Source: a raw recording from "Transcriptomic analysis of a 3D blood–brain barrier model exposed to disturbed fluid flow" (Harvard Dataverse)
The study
The authors build bifurcating vessels in a collagen-based hydrogel, lined with human hCMEC/D3 brain endothelial cells and surrounded by smooth muscle cells and astrocytes. They compare regions of disturbed and fully developed flow, and test what the proteoglycan lumican does in barrier function.

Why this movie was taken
It is one of a set of permeability recordings made to measure tracer leaving the vessel lumen. The file name indicates endothelial lumican siRNA knockdown, with no mention of lumican added to the gel. The assay is inferred from channel and timing: after 24 h of flow, the live vessel is perfused with 4 kDa FITC-dextran at 10 µL/min. Grey is widefield dextran fluorescence; cells are unlabelled, and out-of-focus light is included. Stage position 1 of 2; vessel identity, flow region, flow direction and the delay between dye start and first frame are unknown. 21 frames, about 30 s apart, 0 to 601 s; 1.94 µm per pixel, field 1.3 mm wide (nominal lumen diameter 944 µm). Binned 3x3, one fixed contrast, gamma 0.8, so grey values are not linear and bright areas may saturate. Not registered: whole-field shifts are likely device or stage movement.

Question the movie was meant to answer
How does dextran fluorescence inside and outside the lumen change over about 10 min of perfusion in a lumican-knockdown vessel?

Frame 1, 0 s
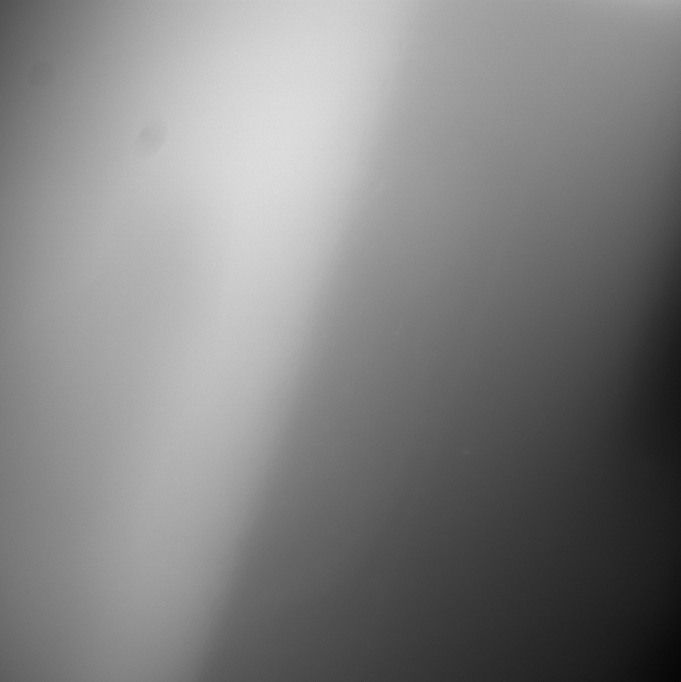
The system is an engineered brain vessel: hCMEC/D3 endothelial cells line a perfused channel in collagen hydrogel, with smooth muscle cells and astrocytes in the surrounding matrix. In brain endothelium, claudin- and occludin-based tight junctions seal the paracellular clefts and vesicle traffic is sparse. The hCMEC/D3 line makes only a moderately tight barrier, probably because its claudin-5 is low (PMC7449095), so some 4 kDa dextran should slip between the cells. Once across, it should spread through the porous collagen mainly by diffusion. Here the endothelium has probably been depleted of lumican, a small leucine-rich proteoglycan that binds collagen, and the recording asks how well that lining retains the tracer.

FITC-dextran has already reached this segment, so the movie does not start from an empty vessel. The broad, brightest band is most likely the lumen, and its oblique flank facing the dimmer side probably marks one vessel wall. The other side of the band fades without a clear wall, and a lumen of nominal diameter would run past the field there. Signal inside the band is uneven, suggesting incomplete filling or a varying depth of dye. Beyond the presumed wall, signal is intermediate and fades to near-dark at the far side. That could be dextran that leaked before recording began, but out-of-focus lumen light or a neighbouring branch could produce it too. One frame cannot separate these; a leak should make the outer signal rise and advance relative to the lumen. The unlabelled cells and their junctions cannot be assessed directly.

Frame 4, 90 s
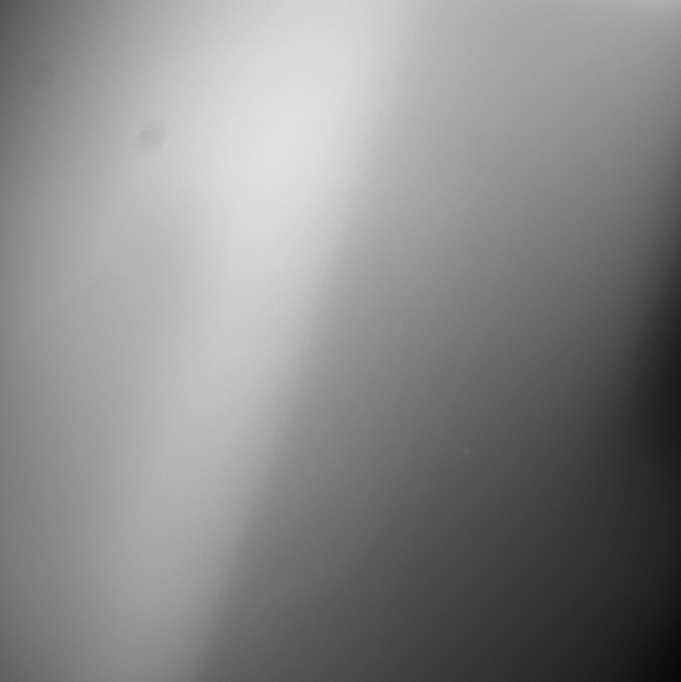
FITC-dextran is probably accumulating in the matrix outside the presumed endothelial wall. The signal there rises modestly over 90 s, mostly in the part alongside the brightest lumen, while the lumen itself brightens only slightly. The wall keeps its position apart from small whole-field shifts, and the far side stays dark, so there is no sign of the wall rupturing or of a front sweeping outward.

If the endothelium is leaking, tracer is likely passing between cells through imperfect junctions and then diffusing. A 4 kDa dextran should spread roughly 100–200 µm in collagen in this time, but the rise is broad and reaches farther than that. Earlier leakage, dye above or below the focal plane, or extra lumen glare could therefore contribute.

At 10 µL/min, a lumen of nominal diameter should flush this field in seconds, so the band's persistent unevenness makes my earlier suggestion of incomplete filling less likely; dye depth or vessel geometry fits better. Without a control vessel, none of this can be attributed to lumican loss.

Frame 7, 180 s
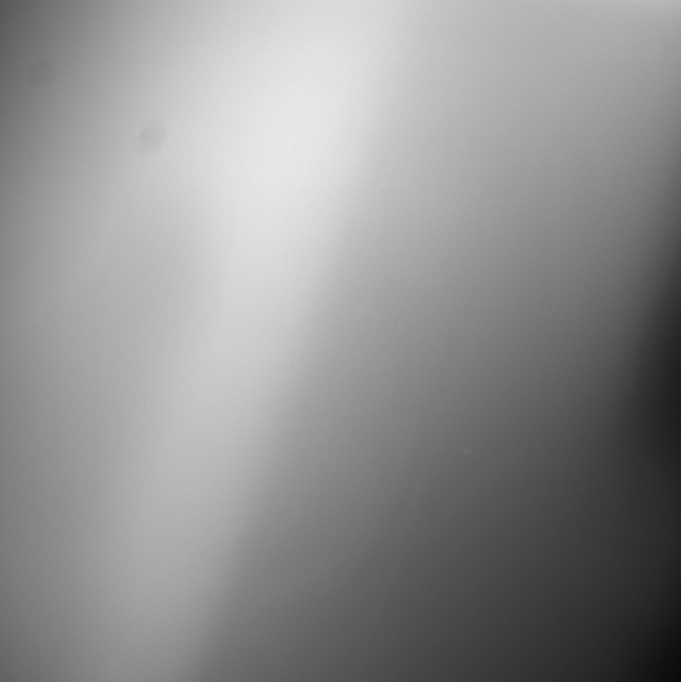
The lining probably continues to leak 4 kDa dextran into the surrounding matrix. Over these 90 s the signal just outside the presumed endothelial wall rises gradually, most strongly along the brightest stretch of lumen and within about 100 µm of the wall. The lumen brightens less, and since none of it is saturated this difference is real. The wall's flank looks softer along that stretch, as expected if tracer builds up against the outer face faster than diffusion carries it away. No focal jet appears, so passage through many imperfect junctions fits better than one tear, but blur could merge several small leaks.

At 150 s the flow carries something bright along the lumen: a faint blurred streak lies just inside the wall, parallel to it, and is gone by 180 s. It is probably an out-of-focus cell or clump smeared during the exposure. Its path supports reading the bright band as the perfused lumen.

Free diffusion could spread dextran roughly 200–300 µm in 180 s, so the strongest, wall-adjacent rise now fits leakage better than it did at 90 s. The far dark border, however, runs roughly parallel to the wall and hardly moves. It is probably a fixed edge of the gel, device or another dye-filled space rather than a diffusion front, so part of the intermediate signal may not be leaked tracer.

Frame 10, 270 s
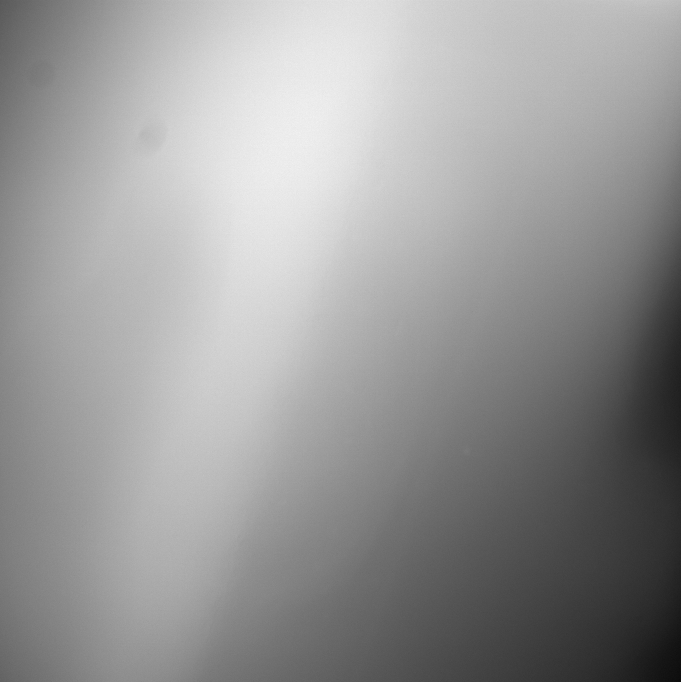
The endothelial lining probably goes on passing 4 kDa dextran into the matrix, with no sign yet of levelling off. Signal outside the presumed wall climbs at nearly the same pace as before and gains about twice as much as the lumen does, so the step in brightness across the wall shrinks and its flank blurs further along the brightest stretch. Glare from the lumen alone should rise in proportion to it. This falling contrast therefore favours real accumulation, and the dimmer stretch of vessel, far from saturation, shows the same.

The zone gaining most has widened outward to roughly 150–200 µm from the wall, as diffusion away from a leaking lining would produce.

Perfusion should keep renewing tracer in the lumen, maintaining the gradient that drives leakage. Farther along the vessel, where the lumen is dimmer, the flank stays sharper and the outer rise is smaller. Relative to the local lumen signal, however, the rise is about the same there, so dye depth or illumination explains the difference better than tighter junctions. The far dark border holds its place, which supports a fixed edge rather than a diffusion front.

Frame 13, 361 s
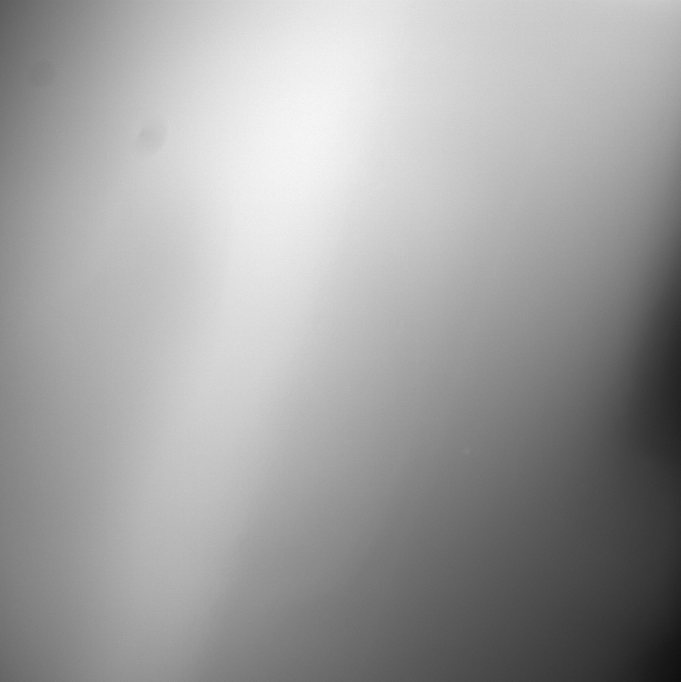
The endothelial lining probably continues to leak 4 kDa dextran at a fairly steady pace. Outside the presumed wall, signal keeps building gradually, again most strongly alongside the brightest stretch of lumen, and the wall's flank softens further there. With neither a surge nor a plateau, the junctions show no sign of abruptly opening or resealing, and the matrix does not yet look close to equilibrium with the lumen.

The gain now extends almost evenly through much of the intermediate zone, roughly 600 µm wide, with a shallow maximum near 200 µm from the wall rather than against it. That outward move fits diffusion, since free dextran could travel about 300–400 µm from the first frame. The gain beyond that reach needs tracer that leaked earlier, or out-of-focus dye. The lumen brightens slightly too, which need not mean more tracer inside: dextran leaked into gel above and below it would add to the same widefield signal. The far dark border does not retreat, again fitting a fixed edge.

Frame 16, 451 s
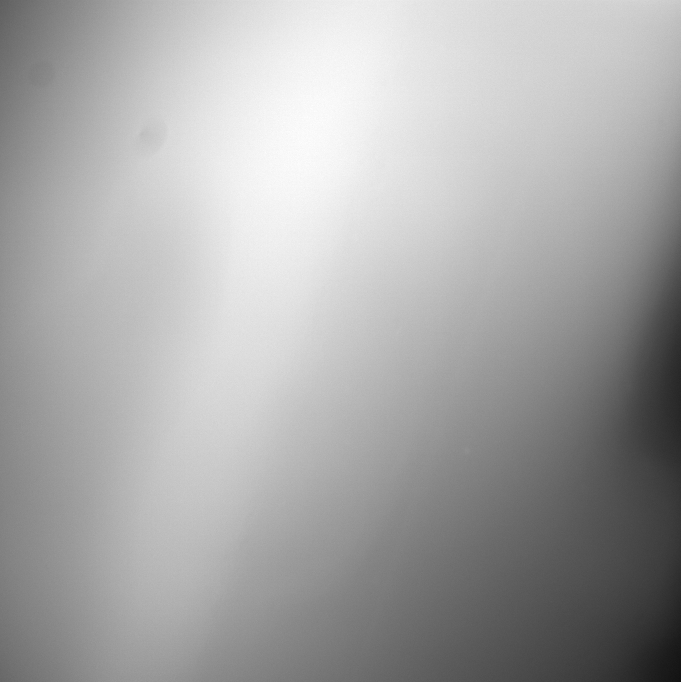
The endothelial lining probably still leaks 4 kDa dextran, and the matrix has not reached a plateau. Just outside the wall the rise is now slowing slightly, while the zone 250–350 µm away gains fastest. That is the order expected if the matrix near the wall approaches the lumen's level and diffusion carries tracer outward. The lumen also brightens at its earlier slow pace and is now almost white, though not yet saturated. Dextran in gel above and below it could explain this, but so could rising dye in the lumen, whose glare would lift the outer signal too. Glare alone would not make the outer zone gain about twice as much as the lumen.

Near 421 s the flow carries bright material through the lumen. Narrow streaks appear along the inner side of the wall, parallel to the vessel, and are gone by 451 s. They sharpen the flank for that one frame without the wall or the rest of the field moving, so they say nothing about the junctions. They are probably out-of-focus cells or clumps smeared during the 0.6 s exposure. A length near 0.7 mm implies roughly 1 mm/s, faster than the 0.24 mm/s mean expected for a nominal lumen at 10 µL/min. The channel here may be narrower, or the flow faster, than nominal. No focal breach appears, and the far dark border stays in place.

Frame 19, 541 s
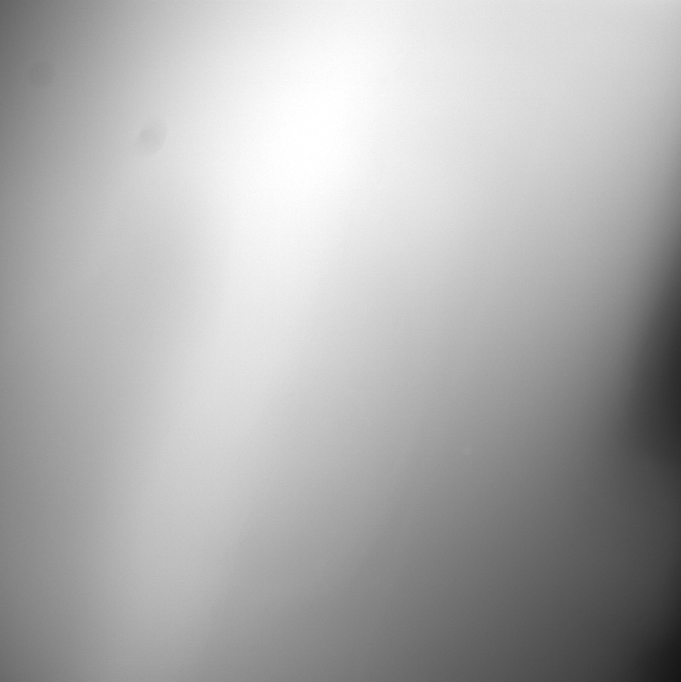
The endothelial lining probably continues to let 4 kDa dextran into the matrix, without a clear plateau after nine minutes. The whole zone outside the presumed wall gains again, most alongside the brightest stretch of lumen. Across the zone the fastest gain lies about 300 µm from the wall, with less right beside it and less toward the far border. The matrix next to the wall is probably nearing the lumen's level while tracer spreads outward. Free diffusion since the first frame could now reach roughly 400–500 µm, so it could account for much of the rise.

The opposite side of the bright band changes much less, but in proportion to its own brightness it has risen about as little as the lumen. It may simply be more lumen, since a vessel of nominal diameter would extend past the field there, so it does not show that one wall leaks more than the other. It does argue against a general rise in illumination as the cause of the outer gain.

Another blurred streak crosses the lumen near 481 s, parallel to the wall and gone by 511 s, probably flowing material again. The lumen's brightest core is starting to saturate, so its signal can no longer be followed there, although dimmer stretches still can. The far border stays in place and no focal breach appears. Absolute permeability, or any effect of lumican loss, still cannot be read from this vessel alone.

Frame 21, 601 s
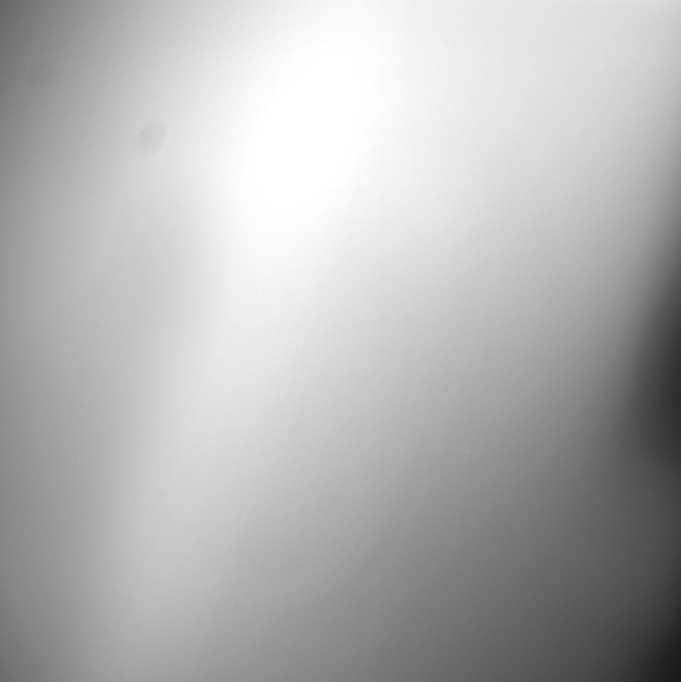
The endothelial lining probably still leaks 4 kDa dextran as recording ends. The matrix outside the wall keeps gaining at an almost constant pace in both of the last two intervals, only slightly slower than at the start. The opposite side of the band continues its slow, steady climb without a step, so nothing suggests a late opening of the junctions.

The abrupt changes are confined to the lumen. At 571 s a thin streak hugs the inner side of the wall at one end of the field and vanishes by 601 s, briefly sharpening the flank. At 601 s a broad band inside the lumen, parallel to the wall, brightens along the whole field. Both are probably bright material carried by flow, although no later frame shows whether the second clears. This band and the spreading saturated core make the lumen's last value a poor reference for leakage.

Over the full ten minutes, matrix signal rises gradually with no clear plateau or focal breach and an essentially fixed far border. The fastest gain starts within about 100 µm of the wall and moves to about 300 µm from it. That fits diffuse passage through imperfect junctions followed by diffusion. Out-of-focus dye must also contribute, because the far part of the zone rises from the first minutes. Whether lumican loss matters needs matched control vessels and unsaturated lumen values.

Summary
HCMEC/D3 endothelial cells line a channel in collagen gel, and their junctions, only moderately tight in this cell line (PMC7449095), should slow 4 kDa FITC-dextran while flow renews it in the lumen. Tracer that passes, probably between cells, then diffuses through the matrix. At 0 s the presumed lumen is already filled, and an intermediate signal lies outside one wall. That outer signal climbs at a nearly constant pace to 601 s. At first it gains most within about 100 µm of the wall; by 451–601 s the fastest gain lies about 300 µm away, while the rise beside the wall slows. The brightness step across the wall shrinks and is nearly lost along the brightest stretch by 601 s. The lumen brightens less, about 18% by 451 s (gamma-corrected), and its core saturates from about 481 s. Brief streaks inside the lumen at 150, 421, 481 and 571 s, and a broad band at 601 s, are probably bright material carried by flow. No focal breach or clear plateau appears, and the far border stays in place. Continuous, diffuse leakage followed by diffusion fits best, with out-of-focus dye contributing an unknown share.

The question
The movie answers this partly. Dextran fluorescence outside the presumed lumen rises gradually over ten minutes and gains about twice as much as fluorescence inside. The frames at 0, 180, 361 and 451 s show this best, before any saturation. Just outside the wall, signal goes from roughly 60% of the lumen's to 80–90% by 451 s, also along the dimmer stretch that never saturates. The outer rise probably reflects dextran crossing the endothelium, since lumen glare alone would keep that ratio constant. Pre-existing signal and out-of-focus dye still prevent a permeability estimate. Knockdown efficiency is not shown. A lumican-supplemented knockdown vessel in the same set also gains signal outside both walls, and grey levels cannot be compared between recordings, so no effect of lumican can be concluded.

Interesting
The zone of fastest gain moves outward from about 100 µm to about 300 µm from the wall. Free 4 kDa dextran, at about 150 µm²/s in water (PMC3821608), would travel on this scale. A highly restrictive wall should keep the gain greatest right at the wall, so this may mean the lining is a weak barrier. Confidence is moderate, because the projection mixes depths and the far zone rises too early for diffusion alone. Confocal dextran imaging beside a cell-free channel would test it.

The matrix beside the brightest lumen gains most in absolute terms, but relative to the local lumen signal the rise is similar all along the vessel. Leakage is therefore probably fairly uniform here, with dye depth or illumination setting the absolute difference. The opposite side brightens little, about in proportion to the lumen, and may itself be lumen, so it is not evidence that one wall leaks more. A wider field showing both walls, with claudin-5 or ZO-1 staining, would settle both.

Streaks about 0.7–0.85 mm long in a 0.6 s exposure suggest material moving at roughly 1 mm/s, several times the mean expected for a nominal lumen. The channel may be narrower or the flow faster than nominal, which would change the shear on the endothelium. Confidence is low. Short-exposure bead tracking would measure it.

The intermediate zone brightens up to the far border, while much of the space beyond stays dark. Dextran may be accumulating against a barrier, such as a gel or device edge, which would distort permeability calculations. A fixed edge is fairly likely; retention there is less certain. Transmitted-light images and photobleaching recovery near the border could separate the two.

